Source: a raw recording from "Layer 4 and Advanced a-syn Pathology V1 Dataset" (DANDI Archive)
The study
Alpha-synuclein preformed fibrils, which seed Lewy-like aggregates, were injected into mouse primary visual cortex (V1), and neuronal calcium was imaged there in vivo months later. The files do not say whether this mouse received fibrils or was a control.

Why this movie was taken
It is one of many runs collected to follow V1 activity, here in live Scnn1a-Cre:GCaMP8s mouse 1805, 6 months after injection. The run is labelled DG, read as drifting gratings; stimulus times are not stored. Two-photon imaging shows GCaMP8s, targeted mainly to layer 4 excitatory neurons; it brightens when they fire and does not label aggregates. Left: fluorescence at fixed contrast. Right: same field, dF/F above each pixel's 30th percentile in this clip, black 0% to white +68%; fine speckle is noise and embossed edges are tissue motion. The clip is raw frames 321-920 of 1500, four averaged per frame (150 frames, 0.4 s apart, 0-59.6 s), resized, smoothed and rigidly aligned (largest shift 4 px); bleaching is uncorrected. Clip time 0 is not the run's start. Spatial scale is not recorded; the picture may be rotated or mirrored.

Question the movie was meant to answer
What calcium activity, if any, do the labelled V1 neurons show during a visual stimulation run, and how is it distributed across cells and time?

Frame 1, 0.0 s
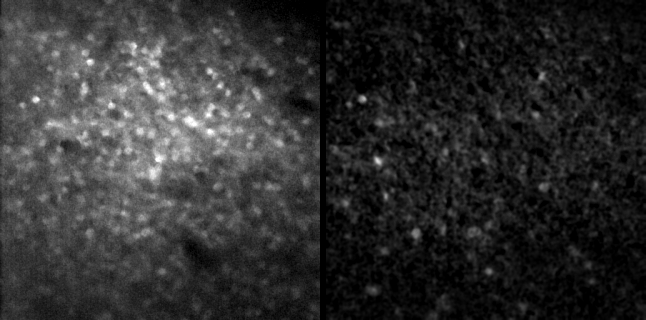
The labelled cells are mainly layer 4 excitatory neurons of mouse V1, the main cortical target of visual input from the thalamus. When such a neuron spikes, voltage-gated channels admit calcium, GCaMP8s binds it and brightens, and the signal fades as calcium is pumped out and buffered. In mouse V1, neurons preferring different grating orientations are known to be intermixed, so a drifting grating should recruit scattered cells rather than one patch. Fibril-seeded alpha-synuclein aggregates could alter synaptic drive or excitability, but this animal's treatment is unknown and the sensor cannot show aggregates.

At this moment the network is mostly quiet with sparse activity. Somata are densely packed in a glowing neuropil, interrupted by dark gaps that are probably blood vessels, yet only a dozen or so cell-sized spots rise clearly above their own baseline, scattered among silent neighbours. The crowded, brightest part of the field contributes few of them, so resting brightness here probably reflects indicator expression, resting calcium or optical access more than current firing. The active cells have probably fired within the last second or so, but one frame cannot separate a visual response from spontaneous firing or show whether they are rising or decaying.

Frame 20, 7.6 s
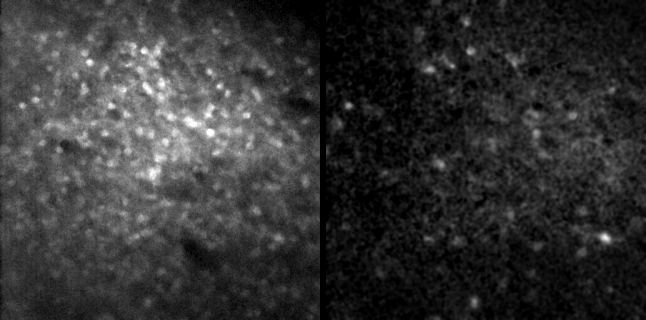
Different small sets of neurons fire in turn, with no single field-wide wave of somatic activity. Two widely separated cells flare around 1.2 s, one of them rising from 0.4 s, and mostly fade by 2.8 s, as expected for brief bursts. Several others rise together at 2.4–3.2 s. By 3.6 s a neuron in the crowded region brightens strongly, with signal also raised beside it, then fades through 7.6 s. GCaMP8s usually decays faster than that after a few spikes, so this cell probably kept firing at a falling rate. A cell weakly active at 0.0 s lights again at 4.4 s together with a nearby neuron that had been quiet, while another cell rises by 6.4 s and is still bright now.

The haze between somata collapses at 1.6 s and again at 5.2–6.0 s, returning at 2.4 and 6.4 s. Diffuse signal from dendrites and axons is known to follow gratings reliably in mouse V1, shown in layer 2/3 (PMC5519560). Other grating runs in this dataset carry a 4 s rhythm that the one spontaneous run checked lacks. The haze therefore probably reports shared, stimulus-paced input, and the turnover of cells would fit changing gratings, although stimulus times are not stored.

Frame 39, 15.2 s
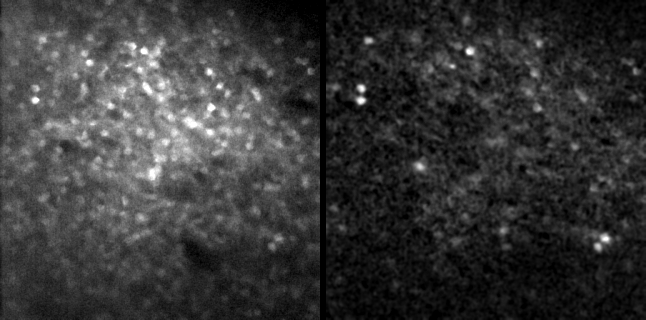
Some neurons now hold their activity for seconds while others give single brief bursts. Two adjacent cells near one edge of the field are both active by 11.2 s and still bright at 15.2 s, with the stronger member changing. Across the field, the cell that was bright at 7.6 s weakens almost to baseline by 9.2 s, then jumps up again at 10.4 s and is joined by its neighbour by 11.2 s. GCaMP8s would normally clear between these times, so repeated firing is more likely than slow decay. Neighbours could share thalamic input or tuning, though two pairs cannot show local clustering. By contrast, an isolated cell flares at 11.2 s and is gone by 12.8 s, and new cells light at 15.2 s.

The haze falls almost to nothing at 9.2–10.0 s and again at 13.6–14.0 s, about 4 s after each previous fall, and returns at 10.4 and 14.4 s. Cell bodies stay sharp and in place throughout, which argues against a focus shift. Neuropil input is probably pausing between stimuli. The first pair stays lit through the second pause, so these cells outlast the shared drive.

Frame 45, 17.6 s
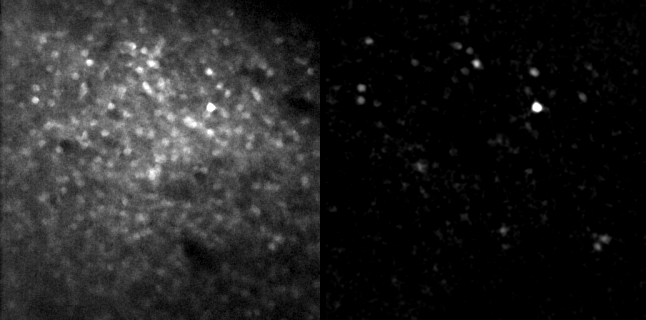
A small group of scattered neurons is recruited almost together, then separates into brief and sustained responders. Around 15.6 s one neuron jumps from faint to very bright, while an elongated cell and several others also rise. The elongated cell loses over a third of its signal by 16.4 s and tapers to 17.6 s, but the strongest one stays bright, probably because it keeps spiking. A cell near it brightens at 15.6 s, dips, then flares again at 16.8 s, so it probably fired a second burst. Elsewhere, one cell dims while its close neighbour, which rose later, outlasts it. Shared visual drive with cell-specific tuning could produce this mix, but so could spontaneous co-activity.

The haze is strongest with the recruitment at 15.6 s, as shared synaptic input would predict, then almost vanishes by 17.2–17.6 s, again about 4 s after its previous fall, while cells remain lit. A pause in stimulus-paced neuropil input is the likely reason. Both long-active pairs weaken too; part of that is real decay and part is loss of the diffuse signal lying over them.

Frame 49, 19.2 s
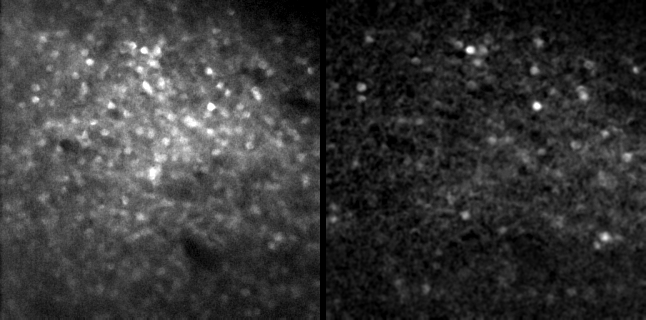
The network goes from near silence to renewed, broader recruitment in about a second. At 18.0 s the haze is gone and only a handful of neurons remain above baseline. By 18.8 s a neuron in the crowded region has flared and stays bright at 19.2 s, while its neighbour, the brighter of the two at 17.6 s, fades. Another cell peaks at 18.8 s and is already dimming, probably after a brief burst, and by 19.2 s several more light up toward one side of the field. The strongest earlier responder declines only slowly, so its firing is probably tapering.

The haze returns unevenly, over one half of the field at 18.4 s and nearly everywhere by 18.8 s, as new somata light up. This is 4 s after its last return, so the next stimulus in a regular series is the likeliest cause. Tissue shifts are too small here to explain it, and movement would not make neighbouring cells change in opposite directions.

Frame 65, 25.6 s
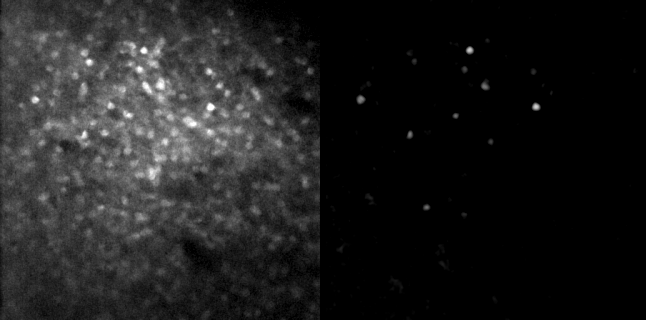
A new, strongly active group of neurons takes over from a fading one. Most responders from 19.2 s weaken by 20.4 s, and one neuron flares alone at 21.2 s and is nearly dark by 22.4 s. The strong responder of the previous cycles fires again from 21.6 s, ahead of the rest. Then, at 22.4 s, several well-separated cells light together, including some barely active just before, as the haze returns. More join by 23.6 s, including the crowded-region neuron that had gone quiet; most stay lit through 24.4 s, suggesting continued firing. A thin streak leading to the strong responder holds its place from 23.2 to 24.4 s, so it is probably that cell's dendrite, filled with calcium during the burst. Synchronous onset with staggered joining suits a new stimulus.

By 25.6 s about ten neurons remain above baseline, mostly dimmer, and almost all background is below baseline. This fall arrives on the same 4 s schedule as the earlier ones, and cell bodies stay sharp and in place. Neuropil input has therefore probably paused between stimuli, and losing that diffuse signal makes the surviving cells look dimmer than their firing alone would.

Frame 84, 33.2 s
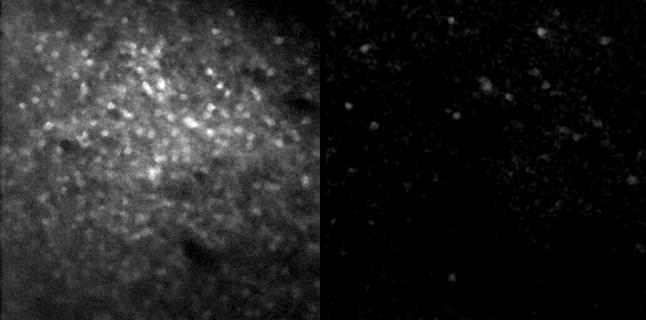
The group that was active at 25.6 s winds down, a brief handover follows, and the population then settles into mostly weak activity. By 26.8 s the background has partly recovered, yet most of that group is no brighter and its strongest members are clearly weaker, so their firing has fallen. A crowded-region neuron is already up at 26.0 s while the haze is low, peaks again at 28.0 s and largely fades by 29.2 s, probably with two bursts. Near it, one of the strongest earlier responders dims as its neighbour flares at 28.0 s, so close cells again take different turns.

From 30.0 s one neuron near the edge of the field stands out and remains active, though weaker, through 33.2 s, when scattered cells light modestly elsewhere. Weakly matching gratings or lower arousal could explain this lull.

The haze keeps rising and falling through the lull, strong at 27.6–28.0 s alongside bright somata but back at 30.4 and 32.4 s with few. Grating-paced input probably still reaches the network, through axons and subthreshold dendritic activity, without making many of these cells spike.

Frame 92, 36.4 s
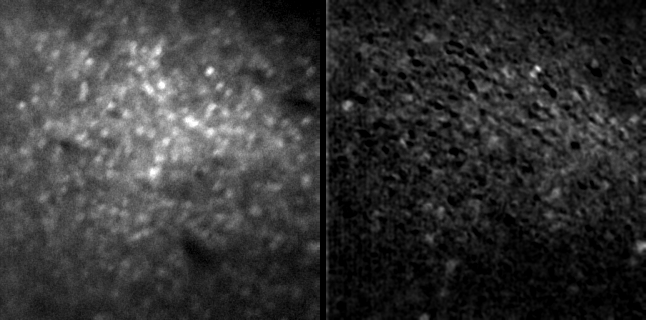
The lull ends with a small, staggered recruitment, and then movement of the brain makes activity hard to read. By 34.4 s two well-separated neurons flare from near baseline; both stay bright through 35.2 s and are largely gone by 36.0 s, longer than one brief burst should last, so they probably kept spiking for about a second. An adjacent pair lights more weakly at 34.8 s, a neuron at the field edge flares at 35.2 s and remains above baseline at 36.4 s, and several scattered cells join at 36.0 s after haze has spread across the field from 35.6 s.

At 36.4 s somata blur and leave dark, embossed holes where they normally sit, so these holes mark displaced cells, not silenced ones. The mouse probably moved. Locomotion is known to raise the visual responses of V1 excitatory neurons, including those in layer 4 (PMC5030095), and could contribute to the recruitment, but no behaviour is shown. The haze came before the blur, so movement of the tissue did not create it; shared neuropil input is more likely.

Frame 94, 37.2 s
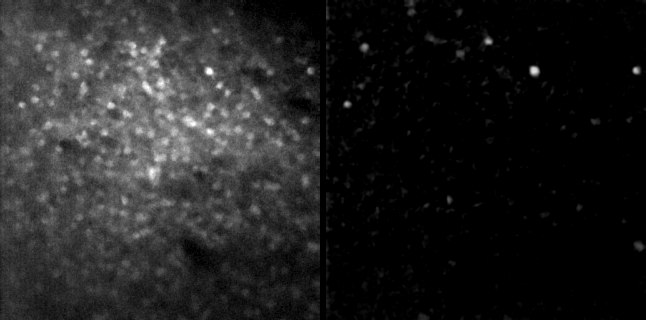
A few scattered neurons keep firing, or start to, as the brain settles after the movement. By 36.8 s somata are sharp again and the dark holes have filled in, which supports displacement rather than silencing at 36.4 s. One neuron, smeared into a double spot during the movement, is clearly active at 36.8 s and stronger at 37.2 s. Another at the field edge also brightens, and a cell near the crowded region emerges. They gain while almost the whole background falls below baseline, so a global brightness change cannot explain their rise; renewed spiking probably does, though recovery from blur could add to it. An edge cell already active at 36.4 s fades, probably winding down.

The haze is gone by 37.2 s, in step with the roughly 4 s cycle seen before, so a pause in stimulus-paced neuropil input probably explains most of this drop. Any boost from arousal stayed selective: most neurons show no rise.

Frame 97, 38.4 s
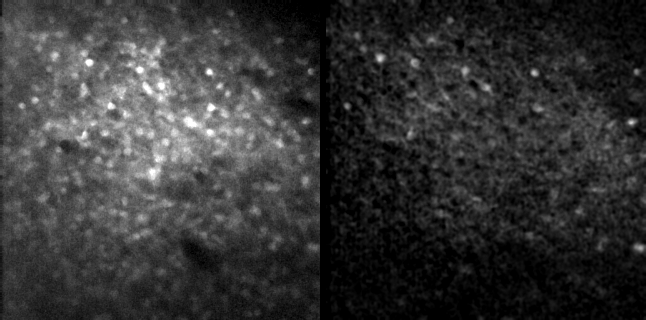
A new recruitment replaces the tail of the previous one. The neuron that was strongest after the movement fades steadily through 38.0 s, as do the edge cell and a few others still lit. Their calcium is probably clearing as firing stops, since the background is no longer falling. At 38.0 s one cell brightens modestly and faint haze begins in the crowded region. By 38.4 s several scattered neurons, most of them near baseline before, light together, and a weak responder at the field edge strengthens.

The haze jumps in the same 0.4 s step, over the crowded region and one side but barely in the outer field opposite, with soma-sized dark spots inside it. A uniform brightness change should lift neighbouring pixels alike, so this favours neuropil input reaching many cells that do not themselves fire. The jump falls where the 4 s cycle would place the next stimulus. Visual onset is therefore the best reading, with somata and neuropil recruited together.

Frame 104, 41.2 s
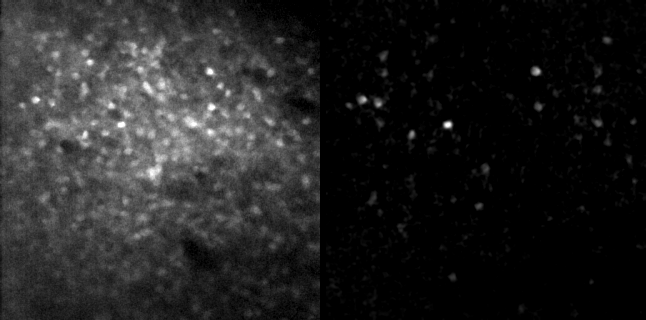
Recruitment broadens, then hands over to other neurons. By 38.8 s more scattered cells and wider haze have joined the 38.4 s group. A neuron near the field edge stays bright through 40.0 s, about 1.6 s, then fades to near baseline by 41.2 s. Between 39.6 and 40.0 s, a neuron near the crowded region goes from baseline to the strongest response; it remains bright to 41.2 s, so it probably keeps spiking. Its neighbour, also bright at 40.0 s, fades sooner. Another neuron, active at 38.4–39.2 s and weaker at 40.0 s, flares at 40.8 s, probably with a second burst. Differently tuned cells following a changing grating could produce this sequence, as could spontaneous firing.

At 41.2 s the haze drops across the field, 4 s after its fall at 37.2 s, so stimulus-paced neuropil input has probably paused again. Two neighbouring cells stay lit or brighten against that fall, so renewed spiking is likely there; the prolonged responders also outlast it.

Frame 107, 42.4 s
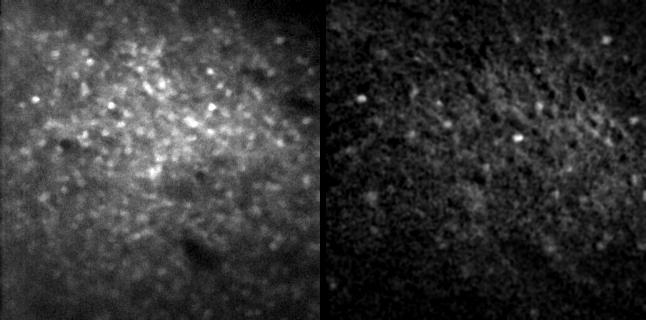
The group from 41.2 s winds down, and a new neuron takes over as haze returns. The strongest neuron near the crowded region, the one near the field edge and one member of the adjacent pair all fade by 42.0 s. They fade while the background recovers, so a brightness drop cannot explain it; their firing has probably slowed or stopped. The pair's other member stays bright through 42.4 s, consistent with continued spiking. A neuron at baseline at 41.6 s appears at 42.0 s and is the strongest by 42.4 s, too large and compact a rise to be haze alone.

Haze starts at 41.6 s as a brief fan-shaped patch around an elongated, resting-bright cell, perhaps dendrites or nearby neuropil, spreads faintly by 42.0 s and covers most of the field at 42.4 s. Its return comes 4 s after the one at 38.4 s, so shared visual drive is likely. Slanted streaks and dark holes at 42.4 s also indicate slight tissue movement; those holes are displaced, not silenced, cells.

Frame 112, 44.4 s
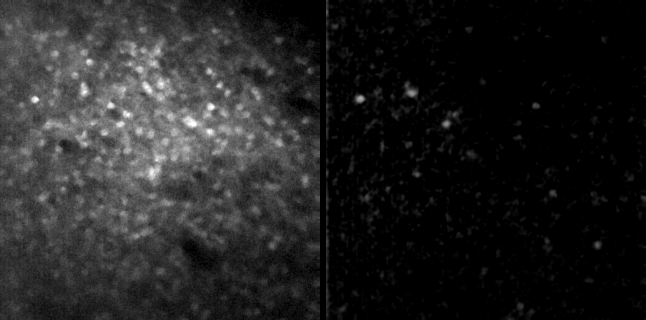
The haze-associated recruitment shrinks to a few neurons that peak in sequence, then nearly all activity subsides. The neuron that took over at 42.4 s holds through 43.2 s, then fades to near baseline by 44.0 s, so its firing probably stopped around 43 s and calcium then cleared. An elongated neuron rises at 42.8 s, peaks at 43.2 s and declines more slowly, suggesting a longer burst with tapering spikes. Another neuron flares only at 43.2 s and is nearly gone by 44.0 s, fitting one brief burst.

The haze thins sharply by 43.6 s while the elongated neuron stays strong, and by 44.4 s the background is below baseline over most of the field. Slight tissue movement, visible as dark holes at 43.2 s, may have added to the earlier haze, but it does not account for a fall that continues after the image steadies; waning neuropil input is more likely. One neuron that had dimmed after 42.4 s brightens again at 44.4 s against that fall, so renewed spiking is likely.

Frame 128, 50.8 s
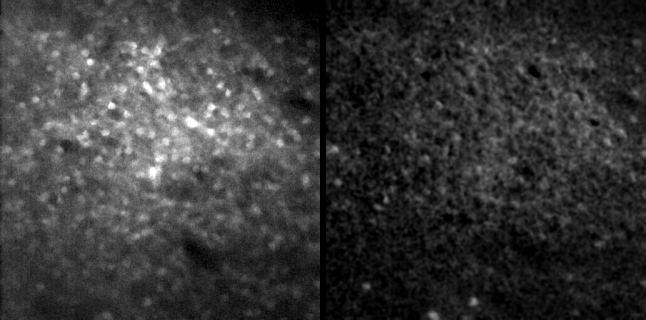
Activity moves from the 44.4 s responders to neurons in the dimmer outer tissue. Those responders fade by 45.6 s, but two brighten again at 46.4 s as haze returns, probably from renewed spiking. At the same moment a neuron near one edge flares strongly from baseline, with faint streaks that may be dendrites; it is already weak by 47.6 s, fitting a brief burst.

On the opposite side, edge cells light at 47.6 s and an adjacent pair follows by 48.0 s, so these neighbours fire together. The pair is weaker at 49.6 s, but the edge cells and several others in the outer tissue stay clear of a background that has almost vanished. At least three remain visible at 50.8 s, suggesting repeated or sustained firing. This spatial bias could reflect shared input or tuning, or chance.

At 50.8 s the haze returns in one step and is strongest over the crowded region, with few somata active there, so many cells probably receive input without spiking. A soma-sized hole in it is a neuron that fired strongly until about 42 s and has been dim since, not a displaced cell.

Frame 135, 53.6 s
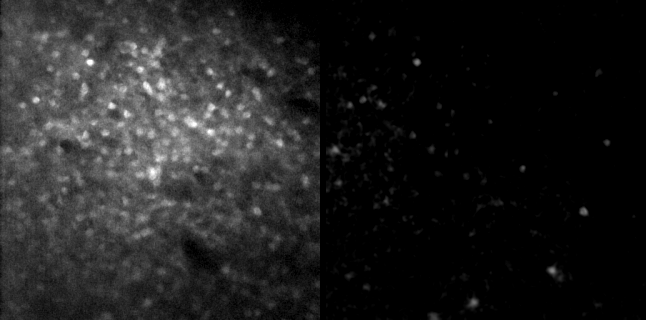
One neuron produces a strong, prolonged response as the haze builds and collapses, then different cells in the outer tissue take over. That neuron jumps from near baseline at 51.2 s to very bright at 51.6 s, stays strong through 52.8 s and fades by 53.6 s. Sustained spiking is likely, because GCaMP8s should have largely cleared after a single short burst.

The haze spreads through the crowded region by 51.6 s with few strongly active somata, then thins by 52.8 s. Cell bodies keep their places throughout. The dark soma-sized spot seen through 52.0 s is a neuron that stays quieter than earlier in the clip, and it stands out only while neuropil around it is bright. Shared input that does not make most of these cells spike is the likeliest source of the haze.

At 53.6 s nearly all background drops below baseline, again 4 s after the previous fall, as expected if neuropil input pauses between stimuli. Against that fall, two outer neurons newly light up and the long-active edge cells, nearly faded at 53.2 s, brighten, so renewed spiking is probable.

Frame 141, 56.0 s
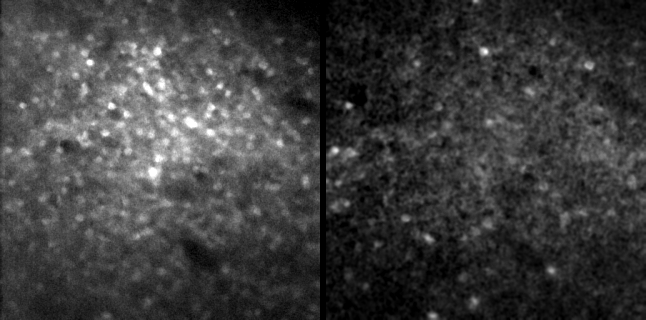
A cluster of neurons along one edge of the field becomes active and stays active while brief responders drop out. At 54.0 s almost the whole field is below baseline, the trough of the 4 s cycle, yet one of these edge cells already stands out. By 54.8 s several light together near it as the haze returns, and the first is still strong at 55.6 s, so repeated spiking is likely. Their proximity could reflect shared input, or chance. Of the two outer neurons newly lit at 53.6 s, one is gone by 54.4 s, fitting a short burst, but the other stays active through 56.0 s. Other outer cells brighten again at 54.8 s, probably from continued firing.

In and beside the crowded region, an adjacent pair peaks around 54.8 s and fades, and another cell peaks near 55.6 s. At 56.0 s two further neurons flare as haze returns broadly, which a shared drive could explain. The soma-sized dark holes in that haze are neurons that fired more earlier in the clip and are now quiet, so they show how selective the recruitment is.

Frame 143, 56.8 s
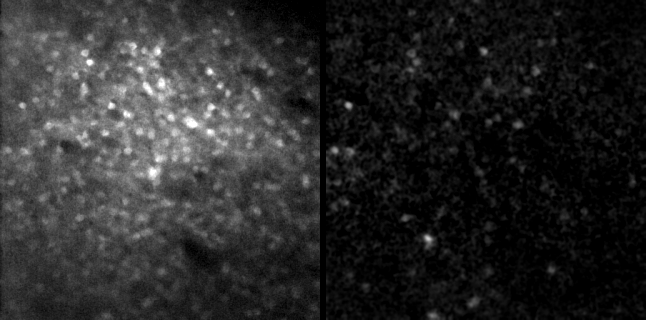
One outer neuron strengthens as the wider recruitment collapses, so activity narrows to a few separate cells. That neuron, modest at 56.0 s, brightens at 56.4 s and is the strongest by 56.8 s although the whole background is falling, so it has probably added spikes. One edge-cluster neuron also holds its signal, consistent with continued firing, while most of its neighbours weaken.

The two neurons that flared at 56.0 s part ways: one is largely gone by 56.4 s, as after a brief burst, while the other stays bright until then and is only fading at 56.8 s. Several cells beside the crowded region appear modestly at 56.4 s, and one remains visible.

The haze thins within 0.8 s while cell bodies stay sharp and in place, so neuropil input has probably waned. A resting-bright soma that was a dark hole at 56.0 s brightens stepwise over the same interval. Its rise against the falling background suggests that this neuron is becoming active again, rather than coming back into focus.

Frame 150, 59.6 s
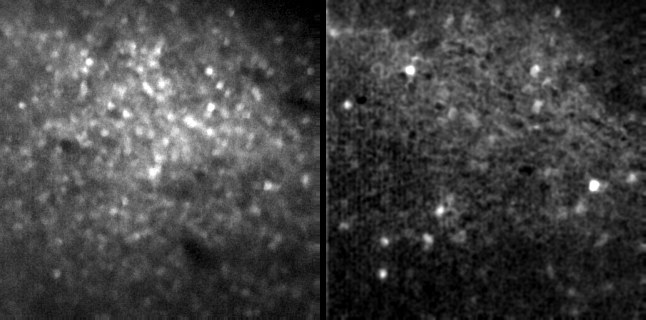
A new scattered group of neurons builds up in steps as some previous responders wind down. The strongest outer neuron stays bright, and a second spot beside it rises at 57.2 s and peaks at 57.6 s on its own time course, so it is probably an adjacent neuron. By 58.8 s both are weaker but still clearly active. An edge neuron stays bright throughout, probably by repeated spiking. One neuron beside the crowded region flares at 58.4 s, and an outer cell follows at 58.8 s while the background is still low, so both began before the wider rise. Two more appear by 59.2 s and strengthen by 59.6 s, one becoming the strongest, as others join.

This staggered recruitment would suit changing visual drive or arousal, but spontaneous activity remains possible. The haze surges at 59.2–59.6 s, probably with shared synaptic input. By 59.6 s, however, somata blur, so tissue movement may add to it. The compact flares that began earlier are firmer evidence of spiking, and the clip ends with activity still sparse and distributed.

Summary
Layer 4 excitatory neurons in V1 receive visual input from the thalamus. When they spike, calcium enters and GCaMP8s brightens, then dims as calcium is cleared. Throughout the clip, small scattered sets of neurons were active in turn while most neighbours stayed near baseline. Some fired briefly, such as two cells around 1.2 s. Others stayed bright for seconds, probably through repeated spiking, including one at 51.6–52.8 s and edge cells around 54–58 s. Groups were recruited nearly together around 15.6, 18.8, 22.4 and 38.4 s and in steps at 58.4–59.6 s, with a lull around 29–33 s. Outer tissue was active early, quiet around 25–32 s, and prominent again after about 47 s. The neuropil haze rose and fell with a dominant 4.0 s rhythm, usually fading for about a second (for example near 1.6, 9.6, 17.6, 25.6, 37.6, 41.2 and 53.6 s) and returning within about 0.4–0.8 s. Some dips fell off this schedule. Brain movement was clear at 36.4 and 59.6 s and slight at 42.4–43.2 s, but cell bodies stayed in place through most haze falls.

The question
The movie largely answers this. Somatic activity is sparse, spread across the field and changing between cells over seconds: compare the active sets at 0.0, 19.2, 38.4 and 59.6 s. The neuropil rhythm points to visual drive. A 4 s component appears in all five grating runs checked, most strongly here and in a second run of the same session, and is absent from the one spontaneous run, which came from another mouse. In this animal's three runs it sits at nearly the same phase relative to run start. Neuropil in mouse V1 is known to follow gratings reliably, shown in layer 2/3 (PMC5519560). Somatic rises are also paced, though less strictly: about 60% fall in the 1.6 s of each cycle when haze returns, against 40% expected by chance. Stimulus times are still missing, so spontaneous firing or arousal may account for individual events, and orientation tuning cannot be judged. Nor can any effect of alpha-synuclein, since treatment is unknown. After striatal fibril seeding, somatosensory cortex was reported to be hyperactive in awake mice (PMC8643497), but nothing here tests that.

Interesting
1. Close neighbours sometimes took different turns (17.6–19.2, 28.0 s) and sometimes fired together (11–17, 48–49 s). Across active cells, near pairs were on average no more correlated than distant ones (0.06 against about 0, with wide scatter), which fits largely intermixed tuning. Confidence is moderate, as there were few near pairs; weak clustering like that reported in mouse V1 (PMC4974656) would be missed. Gratings with logged times would test it.

2. The haze kept cycling when few somata fired (30.4, 32.4, 50.8–51.2 s). Grating-paced input probably reaches many cells without making them spike. Confidence is moderate. A calcium-insensitive red marker and axonal imaging of thalamic input would separate axonal, dendritic and optical contributions.

3. The active set changed gradually: consecutive 4 s cycles shared many cells, while cycles 12 s or more apart mostly did not. Slow steps through grating directions could do this, as could drifting brain state. Confidence is high for the pattern and low for the cause; the stimulus order would decide it.

4. Several of the brightest resting somata showed little dF/F, although about 40% of the brightest fifth gave clear transients, more than dim cells did. Flat cells could be silent, steadily active or overloaded with indicator. Longer recordings and post hoc phospho-synuclein staining of the same cells would help.

